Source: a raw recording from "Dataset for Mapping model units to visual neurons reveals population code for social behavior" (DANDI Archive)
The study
Lobula columnar (LC) neurons carry visual signals from the fruit fly's optic lobe to the central brain, where the axons of each type converge in one optic glomerulus. The authors ask how LC types encode the sight of a female and guide male courtship, using silencing, behaviour, a neural network model and calcium imaging.

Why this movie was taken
It is one of many recordings collected to measure visual responses of five LC types (LC6, LC11, LC12, LC15, LC17). A head-fixed 4-7-day-old male on an air-supported ball faced moving spots or an animated female on a screen to his right. The right-hemisphere glomerulus was imaged by single-plane two-photon microscopy; GCaMP6f brightens with calcium. The LC type and stimulus times are not given. Left panel: fluorescence, fixed contrast. Right panel: smoothed rise above each pixel's 25th percentile in this clip, black (0) to white (148 raw units). The 200 frames cover 59.7 s, about 0.3 s apart, each averaging 15 raw frames, so faster changes are blurred. Sideways motion was corrected; depth motion and bleaching were not. Speckle is photon noise. Scale not recorded; orientation may be rotated or mirrored. The excerpt was not chosen for its content.

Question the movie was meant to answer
Does calcium in these axon terminals change during the visual session, and if so when, where and how strongly?

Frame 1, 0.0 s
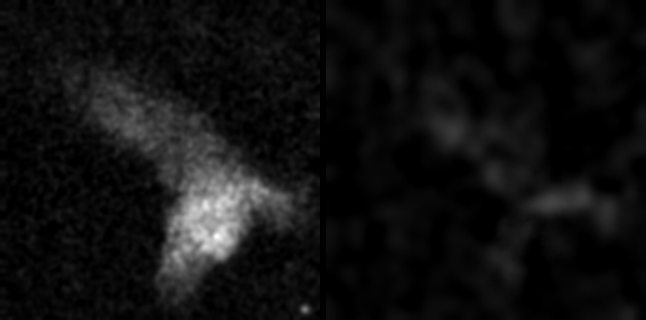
The labelled structure is the shared output station of one LC cell type. Each LC neuron spreads dendrites over a small patch of the lobula and sends an axon to a single optic glomerulus, where many axons of that type intermingle and synapse onto central-brain partners. When a spot or a female excites some of these cells, spikes or graded depolarisation should open voltage-gated calcium channels in the terminals. Calcium then triggers transmitter release and brightens GCaMP6f, which reports it with a lag of tenths of a second. The session asks whether these terminals respond to what the male sees.

The brightest, densest part is probably glomerular neuropil packed with terminals; the dimmer arm is probably the incoming axon bundle or a thinner part of the glomerulus in this plane. Brightness here mixes resting calcium with indicator level and the amount of membrane, so it does not by itself mean activity.

For now the terminals sit close to their own baseline. The rise map is nearly dark over the bright core, with only a weak elevation along the short side prong and fainter patches in the arm. That could be slight local calcium, the tail of an earlier response, or a small shift in tissue depth.

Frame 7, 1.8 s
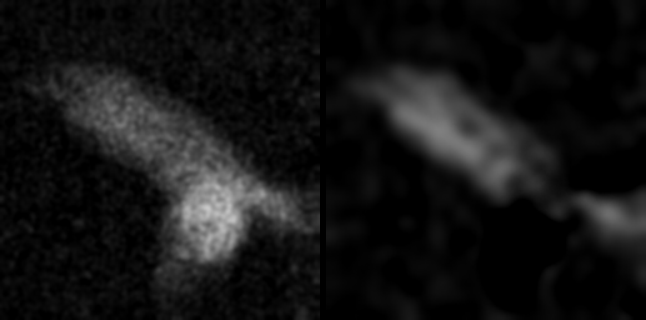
The brain has probably shifted in depth, so the imaging plane now cuts a different level of the glomerulus; this is not good evidence that the terminals fired. Through 0.9 s the terminals stay near baseline. From 1.2 s the arm brightens weakly, then at 1.8 s it jumps, along with the outer part of the side prong. In that same step the arm broadens and reaches farther, while the bright core shrinks to a rounder patch, the neuropil tail below it nearly vanishes, and a small isolated labelled spot fades out.

Calcium entry would brighten terminals in place; it would not redraw the outline or remove a separate structure. In head-fixed flies, walking, proboscis movements or abdominal contractions can push the brain by micrometres, though none is visible here. A modest calcium rise in the arm could still be mixed in, particularly at 1.2–1.5 s, when the outline had barely changed. If the original outline returns with the arm still bright, calcium becomes more likely.

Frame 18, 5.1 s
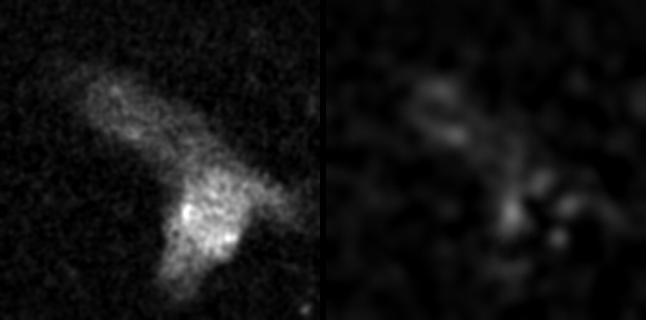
The imaging plane is drifting back toward its original level, so most of the arm's brightening was probably movement in depth rather than terminal firing. The arm and side prong stay elevated through 3.6 s, weaken at 3.9 s, and are close to baseline by about 5 s. The tail and isolated spot recover only slightly at 2.4–2.7 s, dim again while the arm is bright at 3.0–3.6 s, and return together at 3.9 s as the arm falls. That tight opposition is what a plane moving back and forth would produce, although a modest calcium signal could still be mixed in.

From 4.8 to 5.1 s, small bright points stand out within the core, with matching patches of rise. The strongest, on the flank opposite the prong, gains about 40% over its earlier level in one frame and stays up in the next, while the tail and spot hold steady. Calcium entry into individual boutons fits that better than a sweep through depth, since the same outline at 0–1 s showed no such point. Bright membrane newly in the plane is not excluded. Persistence and a gradual fall without further change in outline would favour calcium.

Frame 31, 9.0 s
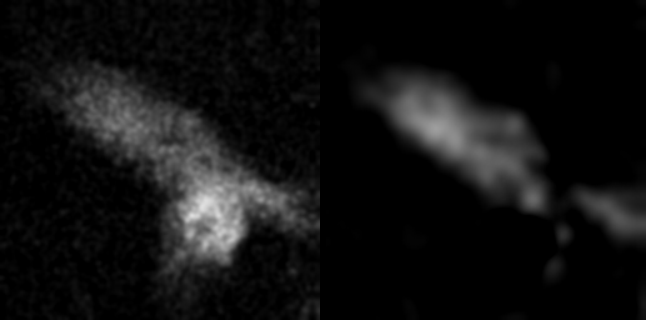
The brain has probably shifted in depth twice more, and between shifts a few terminals in the core give at most a weak sign of firing. The flank point seen at 5.1 s is still bright at 5.4 s and has largely faded by 5.7 s, with the tail and isolated spot in view throughout. About a second of brightness at one place, with a steady outline, fits a short burst followed by GCaMP6f decay. A weaker rise returns at the same point at 6.9–7.2 s, so the same boutons may have fired again, though the plane was moving then.

From 6.0 s the arm and side prong brighten together while the tail and spot dim. The arm partly relaxes through 7.2–8.4 s as the tail recovers, and by 9.0 s it brightens strongly and widens again while the core rounds up, the tail nearly disappears and the spot dims strongly.

This is the same set of changes seen at 1.8 s. Its recurrence strengthens the movement reading, perhaps from intermittent body or gut movements. The empty background around the glomerulus also darkens steadily from 8.4 to 9.0 s, which tissue moving in depth would not obviously cause. It may be stray light falling as the screen changes, in which case a stimulus could both excite the LC cells and make the male move.

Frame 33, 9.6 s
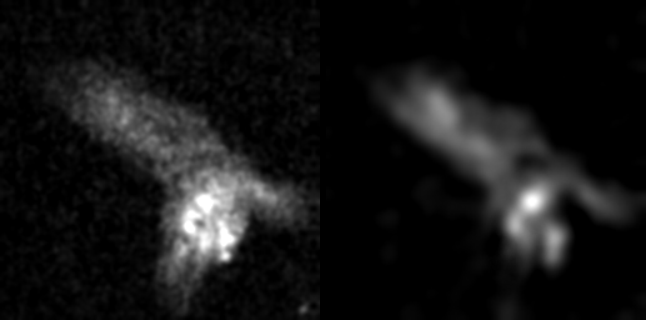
Terminals in the glomerular core are probably taking up calcium now, the strongest candidate response so far. At 9.0 s the core showed little rise. By 9.3 s one patch at its upper edge, near the arm, jumps by about a quarter of its brightness and two weaker patches appear along its flanks. By 9.6 s the flank patches are stronger and the upper patch tops the rise scale.

The plane is also moving, since the tail and isolated spot return, but the arm and prong stay bright, so this is not the usual exchange between arm and core. Frames with a similar overall outline, earlier in the clip, show no comparable rise in these patches, so depth alone explains it poorly. Voltage-gated calcium entry into a subset of terminals or clustered boutons would fit the patchiness and the climb within about half a second.

The empty background around the glomerulus reaches its darkest at 9.3 s, just as the core brightens, and is recovering at 9.6 s. Loss of stray screen light, as a dark object filled part of the display, is a plausible cause. That would make a visual trigger more likely here, but it remains a guess without stimulus times.

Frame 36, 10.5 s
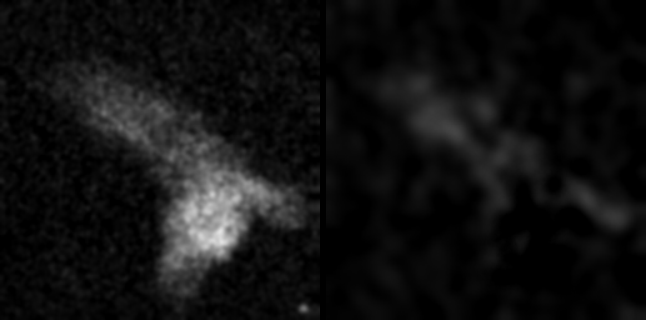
The core terminals return to baseline almost at once, so the calcium rise at 9.3–9.6 s was brief. The upper patch loses roughly three-quarters of its excess by 9.9 s and most of the rest by 10.2 s. Calcium extrusion and buffering could do this after a short burst of firing, but so large a loss in about 0.3 s is at the fast end of what GCaMP6f usually allows.

Between 9.6 and 9.9 s the tail and isolated spot stay in view and the core's outline barely changes, which favours calcium. The faint remnant keeps the same arrangement of patches, as decay in place would. The alternative is that the drifting plane passed through a thin layer of bright boutons, and the arm also dims sharply at 9.9 s.

The empty background recovers to its usual level in the same frame, so the core's response ends as the suspected screen event ends. Visual drive stopping would fit, though movement could also have been triggered and released by the same event.

The arm then fades more slowly through 10.5 s as the tail holds or fills slightly, probably the last of the depth recovery. I hold the calcium reading with moderate confidence; a repeat with a steady outline would settle it better.

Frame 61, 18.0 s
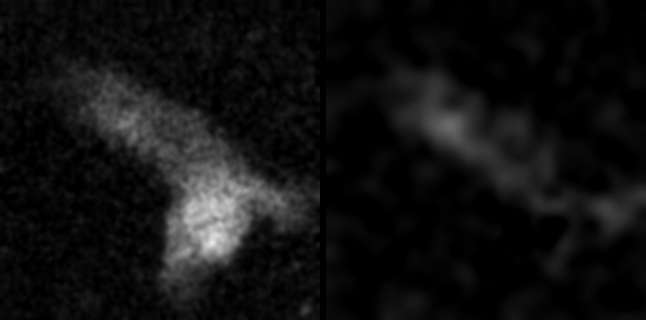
Terminals in the glomerular core probably take up calcium near 16.8 s, on a steadier plane than at 9.6 s. The tail and lower core first rise mildly while the arm dims at 12.3–12.6 s, a plane offset in the direction opposite to the arm-brightening shift. That familiar shift then interrupts at 13.5 s, with arm and prong bright and the tail thin, and relaxes by about 14.7 s.

From 15.6 s the opposite offset returns, and on top of it the lower core brightens sharply at 16.5–16.8 s, with compact points along its lower edge and a weaker extension toward the arm. The arm stays dim, and the outline, tail and isolated spot stay largely in place. Firing in a subset of LC axons would raise calcium locally like this; a visual cause remains a guess. The points sit lower than the strongest patch at 9.6 s, so different boutons are involved.

The points are still bright at 17.1 s and have lost most of their excess by 17.4 s, before the outline changes, a fall GCaMP6f decay allows. The broader tail and lower-core rise lasts to 17.7 s and belongs to the offset. At 18.0 s the arm and prong brighten as the tail thins: the depth shift is returning.

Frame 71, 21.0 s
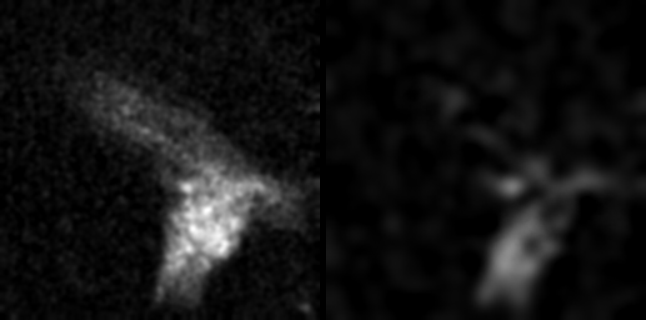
The brain has probably drifted through its usual level and out the other side, so the broad late rise in the core and tail is an uncertain sign of terminal firing. The arm and side prong are bright at 18.3–19.2 s while the tail sits below its usual level, then the arm fades to near baseline by 20.1 s. Patches in the core and at the base of the prong rise by 20.4 s. By 21.0 s the rise fills the lower core and tail, with a compact bright point where the core meets the arm.

Calcium entry into some terminals could produce this climb over about a second. But the outline changes too: the tail broadens and lengthens and the arm narrows, which suggests a new level of neuropil coming into the plane. The rise in the lower core is diffuse, without the compact points of 16.8 s, so this is not a repeat of that event.

The junction point is a better calcium candidate. It grows in one place from 20.4 s to 21.0 s, and the similar plane offset at 16–17.7 s did not show it. It lies closer to the arm than the strongest patch at 9.6 s, so it is probably a different group of boutons.

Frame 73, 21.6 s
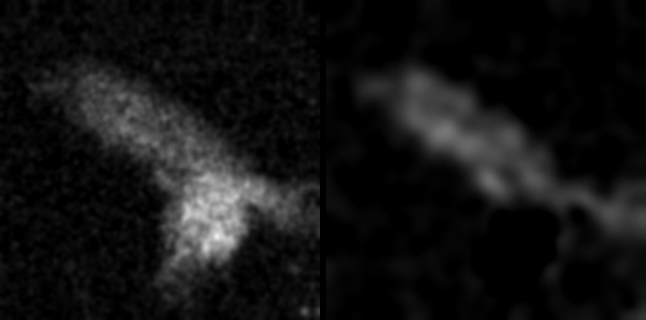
The brain has probably swung back through its usual depth toward the arm-brightening level, so this fall in the core is poor evidence of calcium clearance after firing. At 21.3 s the lower core and tail are already losing their rise while the arm starts to brighten. By 21.6 s the arm has widened and lengthened, the prong has brightened, the tail has thinned, and much of the core shows no rise at all and looks dimmer than before. Calcium extrusion could return terminals to rest this quickly, but would not reshape the neuropil. The isolated spot is still visible, unlike in the strongest earlier shifts, so the displacement may be smaller; some calcium in the arm remains possible.

During the swing, the junction point of 21.0 s weakens, a second patch beside it brightens at 21.3 s, and weaker patches remain at 21.6 s. The bright points change place from frame to frame, which suits neuropil sweeping through the plane better than one group of boutons decaying. They lie closer to the arm than the core patches of 9.6 s and differ from them in arrangement, so they do not explain that event.

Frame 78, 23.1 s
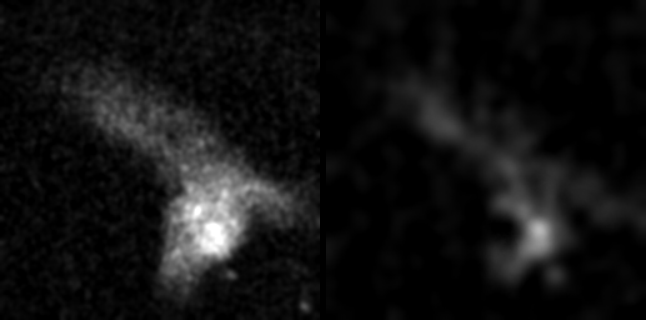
Terminals in the lower core probably take up calcium at the end of this interval, after the brain has drifted back from another depth shift. The arm and prong peak near 21.9 s, then fade through 22.5 s as the core and tail refill, the usual sign of the plane returning. By 22.8 s most of the glomerulus is near baseline.

Then, within one frame, a compact patch on the core's lower flank brightens strongly, with a weaker point higher in the core. The patch sits where the core was already brightest at 22.2–22.8 s, and the tail, arm outline and isolated spot barely change. Calcium entry into a cluster of boutons fits this in-place, abrupt rise better than a sweep through depth; whether a visual stimulus drove it is unknown.

A tiny labelled point also appears just outside the core. It could be an active bouton on a fine branch, or a structure newly entering the plane, so movement is not excluded. A decay over several frames with this outline unchanged would support calcium.

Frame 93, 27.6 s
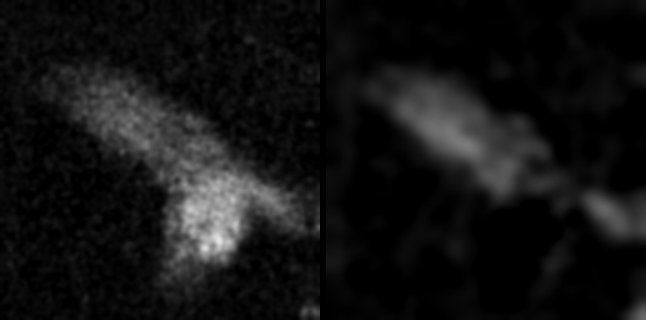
Terminals in the lower core probably have a second brief calcium rise near 25.2–25.5 s, on top of a slower drift in depth. The compact patch from 23.1 s loses about half its excess by 23.4 s and declines further by 23.7 s, while the tail, arm and isolated spot hold steady. That is the decay in place that calcium followed by GCaMP6f unbinding should give. The tiny point beside the core fades faster and is gone by about 24 s.

From 24.0 to 27.0 s the tail and lower core stay mildly elevated while the arm is dim. This is probably a plane offset opposite to the arm-brightening shift, rather than sustained firing. At 25.2 s compact points along the lower edge, with part of the upper core, brighten above that level; they peak at 25.5 s and have lost most of the excess by 26.1 s, with little change in outline. The points have nearly the arrangement seen at 16.8 s, so the same boutons probably fired twice. Other moments at this offset do not show them, which makes depth alone unlikely, although some movement remains.

By 27.3–27.6 s the arm and prong brighten as the tail thins and the core loses its rise: the familiar depth shift has returned.

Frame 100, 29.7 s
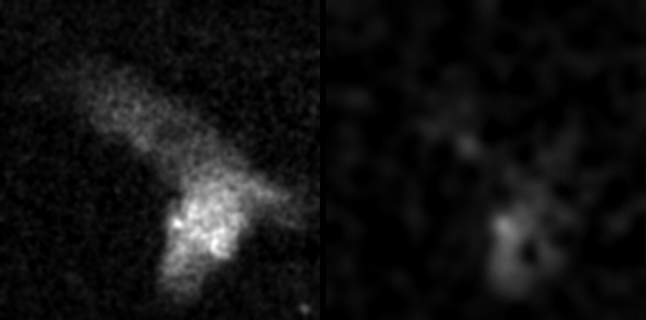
Terminals along the core's flank opposite the prong are probably taking up calcium at 29.7 s, just after the brain settles back from its depth shift. The arm and prong lose most of their rise between 27.6 and 28.8 s while the core and tail refill, the familiar return of the plane. From 28.8 to 29.4 s the glomerulus sits near baseline, with only weak, changing patches, so these terminals show no sustained response.

Then, within one frame, a compact point on that flank brightens by nearly half, with a weaker rise running down into the tail. The isolated spot stays in view and the outline changes little, so calcium entry into a few boutons fits, and the onset is fast enough for a short burst of spikes. The arm dims slightly as the tail brightens, which suggests a small plane offset like that at 24–27 s and may explain the weak rise in the tail. But that earlier offset showed no such point on the flank, so a bouton cluster drifting into view explains it less well than firing does. Only the first frame of this rise is visible, so its decay is still untested.

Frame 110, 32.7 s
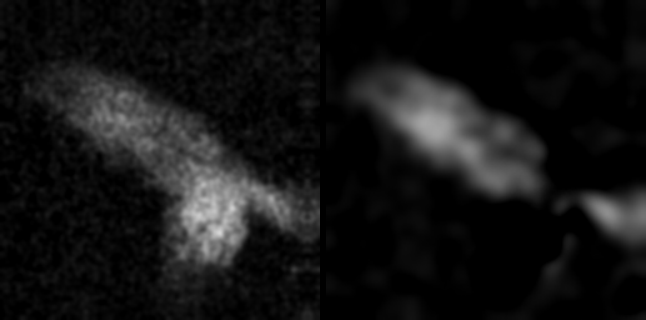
Terminals along the flank opposite the prong probably take up calcium at 31.2–31.5 s, before another large depth shift ends the view. The flank point from 29.7 s is still bright at 30.0 s and has lost most of its excess by 30.3 s, with the outline steady, which fits a brief burst followed by GCaMP6f decay. A mild rise then lingers in the lower core.

At 31.2 s a short chain of bright beads appears along that flank, and the rise spreads through the lower core and toward the base of the prong. The beads keep the same arrangement at 31.5 s and are almost gone by 31.8 s. The isolated spot and tail stay in view and the arm brightens slightly rather than dimming, unlike the opposite plane offset at 24–27 s, so firing along one or a few LC axon arbors fits. The beads lie close to the 29.7 s point but not at it, so a neighbouring group of boutons is probably active; dense boutons crossing the plane remain possible.

The mild lower-core rise at 31.8–32.1 s, with the arm dim, probably reflects that offset. At 32.7 s the arm and prong brighten and extend as the core dims and the tail and spot nearly vanish: the familiar shift, not terminal firing.

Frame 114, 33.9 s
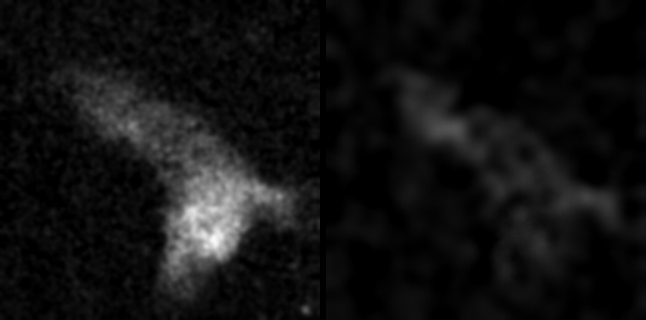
The brain is probably settling back to its usual depth, and the terminals show no convincing calcium response of their own as it does. The arm and prong lose their rise steadily over about 1.2 s, while the tail lengthens and the isolated spot returns, faint at first and clear by 33.6 s. GCaMP6f decay could be this slow, but calcium clearance would not rebuild the tail or restore a separate structure.

Midway, at 33.3 s, a patch at the core–arm junction and compact points at the core's lower edge brighten, then largely vanish by 33.6 s. A brief burst in a few boutons is possible. But the lower core was refilling at that moment, and the junction patch lies close to those seen during the 21.0–21.6 s swing, which suggests neuropil crossing the plane. Neither matches the core patches of 9.6 s in place or arrangement, so this adds nothing against a calcium rise there.

By 33.9 s the lower core is bright but barely above baseline, so its brightness probably reflects densely packed labelled terminals rather than new firing.

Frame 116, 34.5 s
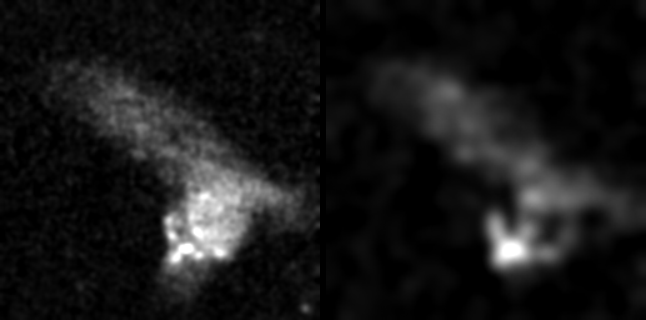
A small set of axon terminals on the core's lower flank, opposite the prong, probably takes up calcium by 34.5 s, the clearest candidate so far. At 34.2 s only faint points mark the core's lower edge. One frame later a chain of bright beads lines the flank and lower edge, and the rise map tops its scale in a forked patch while most of the upper core rises much less. The beaded, branching form looks like boutons along one or a few LC axon arbors. A short burst opening calcium channels in just those cells would produce it.

The plane is also shifting slightly, since the arm and prong brighten. But earlier shifts toward this level, at 1.8, 9.0 and 32.7 s, revealed no such beads, so depth alone explains them poorly.

Several beads occupy the same positions as those at 31.2–31.5 s, when the arm was much dimmer and the plane lay on the other side of its usual level. The same boutons lighting up at two different depth offsets favours repeated calcium entry over a bright layer crossing the plane. The 29.7 s point was a different spot nearby. A visual trigger is still a guess, and the decay is not yet visible.

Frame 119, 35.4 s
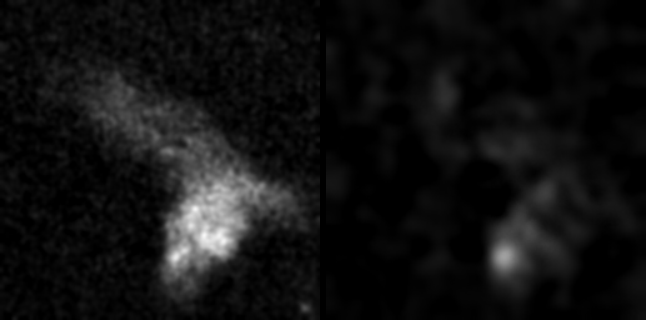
The same few axon terminals on the core's lower flank brighten twice, probably from two short bursts of firing. The forked patch weakens at 34.8 s, returns in nearly the same shape at 35.1 s, then shrinks to a single weaker point by 35.4 s. One or a few LC axons opening calcium channels in the same boutons twice, about 0.6 s apart, would explain this.

The arm fades throughout while the tail refills, so at 35.1 s the beads are bright again with little of the arm shift. That separates them from the usual movement pattern and supports calcium.

The dip at 34.8 s is uneven. The brightest bead loses only about a third of its excess, which GCaMP6f allows in 0.3 s, while the bead beside it loses about three-quarters, which is fast. The point at the core's lower edge returns partly with the fork at 35.1 s, but the bright patch inside the core does not. A wobble of the whole plane should have brought them back together, so separate activity in different boutons fits better, although a small wobble may add to the dip. Calcium remains my preferred reading.

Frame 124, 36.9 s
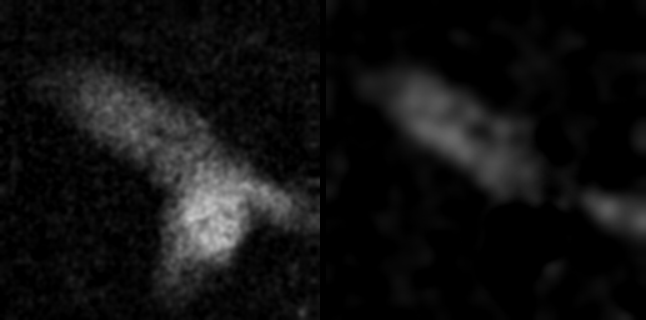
The active boutons on the core's lower flank are probably clearing their calcium, and the fall can be followed with a nearly steady outline. The bright point weakens by 35.7 s and has almost gone by 36.6 s, while the tail and isolated spot stay in view and the arm is dim. Extrusion and buffering, followed by GCaMP6f decay, would fit that fall of about a second.

The decay is not clean, though. At 36.0–36.3 s the rise is weaker but spreads across the lower core toward the prong side. Other terminals may be weakly active, or the plane may sit slightly to the opposite side, as at 24–27 s.

At 36.9 s the arm and prong brighten within one frame as the core and tail dim and the spot fades: the familiar depth shift. It reveals no beads on the flank, which strengthens the calcium reading at 34.5 s.

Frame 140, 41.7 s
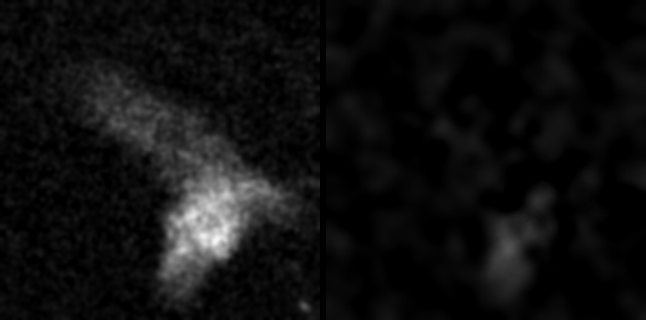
The brain is probably drifting through two more depth cycles, and the LC terminals show no convincing calcium response of their own. The arm and prong peak near 37.2 s and fade to 39.3 s while the tail fills out and the isolated spot returns. They brighten together again at 39.6–39.9 s as the core loses its rise and the spot dims, then relax by 41.7 s. Slow calcium clearance might contribute to the first fade, but would not restore the tail and spot.

After each return, a weak rise settles in the tail and lower core, at 39.3 and 41.7 s, while the arm is near baseline. This repetition favours a slight opposite offset of the plane, and makes weak firing a less likely cause of the similar rise at 36.0–36.3 s.

A faint arc in the lower core at 40.8 s could be a few active boutons, but it appears while the plane is still returning. The flank beads do not reappear in these frames despite repeated sweeps through depth, which supports calcium at 34.5 s.

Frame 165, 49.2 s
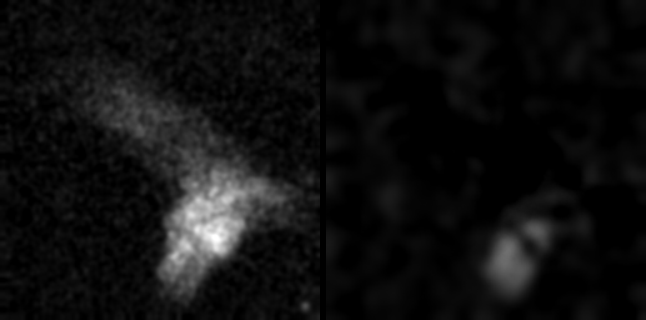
The brain has probably settled at a plane offset opposite to the arm-brightening shift, and the LC terminals show no clear response beyond it. From 42.9 s the tail and lower core stay elevated for over six seconds. Meanwhile the arm and prong sit 15–20% below their level at the start of the clip, a drop the rise map cannot show, while the tail is more than 20% brighter. Sustained calcium entry from tonic firing could hold boutons bright this long, but would not dim the arm and prong of the same cells at the same time. The arm-brightening shift that had recurred every few seconds is absent, so the fly may be moving less.

On this plateau, the tail and lower core rise further at 45.3–45.6 s, with a compact patch toward the prong, and have eased by 46.5 s. A short burst in some terminals is possible, with a fall GCaMP6f decay allows, but a deeper excursion fits as well. The rise is broad and lacks the compact lower-edge points of 16.8 and 25.5 s, so it says little about those events. A similar patch toward the prong persists to 49.2 s.

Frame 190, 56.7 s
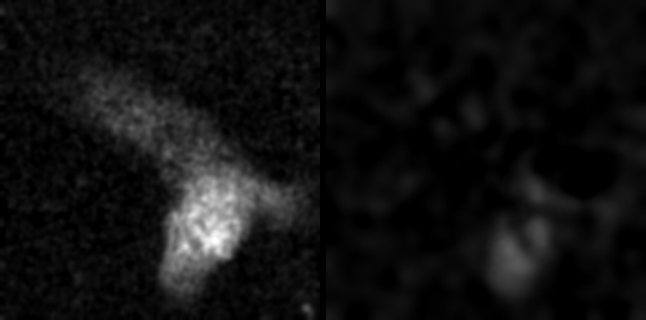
Terminals across the lower core and tail probably take up calcium at 52.2 s, the broadest rise seen with a steady outline. At 51.9 s the glomerulus is at its plateau level. One frame later the lower core toward the prong brightens by about a quarter, the tail rises with it, and even the arm and prong lift slightly. The core stays bright at 52.5 s and fades over about a second, while two patches, on the tail's outer flank and in the prong-side core, remain at 52.8 s. Arm and tail rise together here, unlike in either depth offset, so firing spread over many LC axons fits better than movement.

The empty background around the glomerulus darkens from 51.6 s, is darkest at 52.2–53.1 s and recovers abruptly at 53.4 s, much as at 8.4–9.9 s, when the core also brightened. Stray screen light lost as a dark object filled part of the display would explain it, so a visual response is plausible but unproven.

At 54.9 s the flank beads of 31.2 and 34.5 s flash again at the same positions, with the tail and isolated spot steady, and most of the excess has gone by 55.2 s. Recurrence in the same boutons, without the arm shift, strengthens calcium entry there.

Otherwise the mild tail elevation persists to 56.7 s. Part of it may come from the reference itself: repeated shifts thinned the tail and lowered its 25th percentile.

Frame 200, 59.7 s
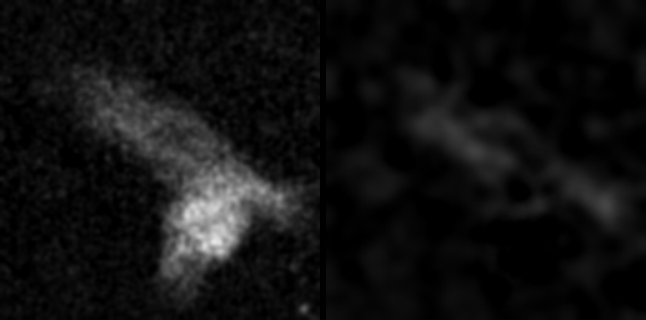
The brain is probably drifting slowly back toward the arm-brightening depth, so the long plateau in the tail and lower core ends without good evidence that tonic firing sustained it. The rise moves progressively through the glomerulus: it lies in the tail and prong-side core at 57.3–57.6 s, weakens by 58.2 s, spreads up the core at 58.8 s, and by 59.7 s has left the tail and lower core for the arm and prong. The tail thins over the same second or so. Calcium clearance could empty the terminals this slowly, but a handover with thinning neuropil better fits a sweep in depth. The isolated spot stays clear, so the displacement is probably small.

The band at 57.3 s could include a brief burst in some boutons, but it is modest.

Across the clip, the flank boutons that lit up at 31.2, 34.5–35.1 and 54.9 s remain the best candidate for local calcium entry, and the rise at 52.2 s the best for a broader one. Without stimulus times or a depth reference, none of these changes can be called a visual response with confidence.

